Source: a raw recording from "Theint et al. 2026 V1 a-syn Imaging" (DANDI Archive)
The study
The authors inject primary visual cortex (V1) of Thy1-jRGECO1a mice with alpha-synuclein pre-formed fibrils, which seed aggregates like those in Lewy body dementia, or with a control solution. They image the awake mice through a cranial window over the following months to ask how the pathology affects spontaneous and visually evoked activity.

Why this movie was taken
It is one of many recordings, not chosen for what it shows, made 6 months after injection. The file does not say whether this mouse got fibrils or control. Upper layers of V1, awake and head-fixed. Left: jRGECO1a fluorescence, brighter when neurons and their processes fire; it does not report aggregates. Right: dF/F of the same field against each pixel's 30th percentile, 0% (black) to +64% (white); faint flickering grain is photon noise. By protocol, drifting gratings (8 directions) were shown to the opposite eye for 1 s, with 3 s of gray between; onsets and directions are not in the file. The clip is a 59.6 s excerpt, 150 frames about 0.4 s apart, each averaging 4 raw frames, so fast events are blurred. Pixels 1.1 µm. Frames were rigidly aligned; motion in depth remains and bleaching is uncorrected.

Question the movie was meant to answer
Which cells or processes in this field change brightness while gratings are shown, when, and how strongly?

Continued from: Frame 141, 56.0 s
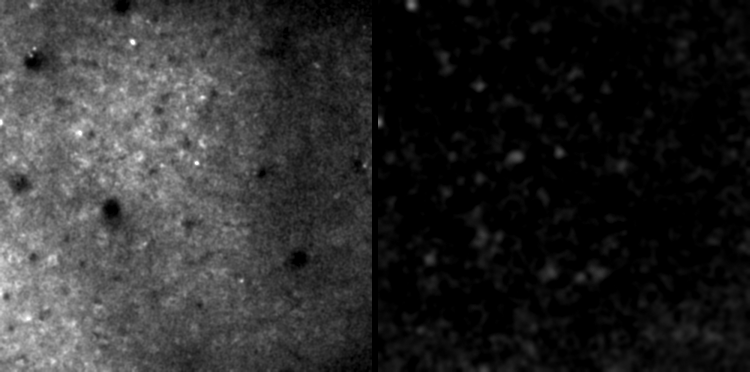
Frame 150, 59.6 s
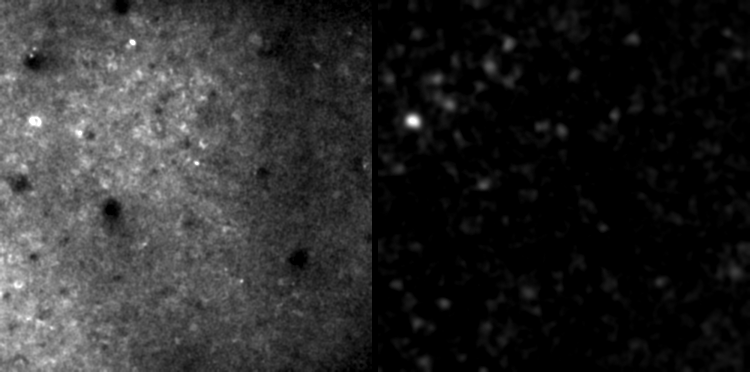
One upper-field neuron bursts strongly as the clip ends, after V1 recovers unevenly. At 56.8 s an upper corner is about 9% below its usual level while the opposite corner is already above it; the corner soma seen at 56.0 s is gone with its surroundings. The boundary of this dim region runs diagonally and fades by 58.4 s. The inactive puncta stay sharp, including the brightest one, so regional quiet explains the pattern better than a tilt.

A lower-corner cell is seen only at 56.8 s, whereas an upper-central soma recurs through 57.6 s, brightens at 58.0 s and then fades. Three upper-field neurons stand out at 58.4 s. The final neuron, undetectable then, saturates dF/F at 59.2 and 59.6 s; it is the ring-like soma that led at 18.8 s and fired at 27.2 and 31.2-32.0 s, again a multiple of about 4 s later, within half a second.

Across the clip, somatic firing is sparse and shifting, but the strongest rhythm of the neuropil has a 4 s period, the grating cycle. Without stimulus times no single burst can be called a response.

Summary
In upper-layer V1, spikes admit calcium that brightens jRGECO1a, and pumps then clear it. Here most excitatory neurons stay near baseline, while a few at a time flash and membership keeps changing. Some return: a lower-corner pair fires together at 0.4–0.8, 8.4, 12.8, 14.0 and 26.0 s, and one member alone at 32.8 s. One upper-field neuron leads at 12.0–12.8, 16.4, 23.2 and 26.4 s. Wider recruitment comes at 12.8–13.2, 36.0, 40.0–40.4, 43.6 and 46.8 s.

The neuropil swings from about 9% above its usual level (46.8 s) to 15–18% below it (20.4, 44.4 and 52.4 s), and in the deep lows almost no soma is active. Inactive puncta keep their contrast through these lows, so a shared fall in neuropil calcium explains them better than lost focus. Only at about 9.2–10.4 s do the puncta blur, so only there is substantial motion supported. Somatic losses within 0.4 s fit the 110–180 ms half-decay of jRGECO1a in Thy1 mice [PMC6181368].

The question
Partly answered. Scattered somata change most, often for 0.4–1.2 s; the strongest reach or exceed the +64% display limit, so their true peaks are unknown. The clearest are at 0.8, 8.4, 12.0–13.2, 19.6, 36.0, 41.2, 42.0 and 59.2–59.6 s. Neuropil changes less, but across the field.

The neuropil's strongest rhythm has a 4 s period, the grating cycle (about 1–5% probability by chance, depending on the test). The same period is strongest in two other mice viewing gratings and in none of three black-screen recordings, two of them from this mouse. About 16 of 90 bright sites here also follow it, against 4–5 expected by chance, though nearby periods reach 11. So the activity is probably coupled to the stimulus cycle. Without onsets and directions, it cannot be said whether gratings raise or lower the signal, and no single burst can be called a response. The clip also cannot show an effect of alpha-synuclein.

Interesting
1. One ring-like upper-field soma peaks near 2.8, 11.6, 15.6, 18.8, 27.2, 32.0, 35.2 and 59.2 s, nearly always at the same part of a 4 s cycle, and skips many cycles. A direction-tuned neuron would do this. I am moderately sure of the timing, less of the cause, because it was picked out among many cells. Recovering stimulus onsets and directions and testing its tuning over the whole session would decide.

2. The deep lows at 20.4, 28.4, 44.4 and 52.4 s silence somata and neuropil together, and lie multiples of 4 s apart. Visual suppression, arousal changes or brief network down states could cause them. I am fairly confident that they are not defocus, and not confident of the cause. Pupil, running and local field potential recordings with stimulus times, and a calcium-independent reference, would separate these.

3. A few compact puncta stay bright in raw fluorescence from 0.0 to 59.6 s with little matching dF/F. They may be lysosomal indicator, as reported for jRGECO1a [PMC4846379], or autofluorescent lipofuscin. I am confident they persist, but not what they are. Lysosome (LAMP1) staining, spectral imaging and unlabelled littermates would help; phospho-synuclein staining could test any overlap with aggregates.

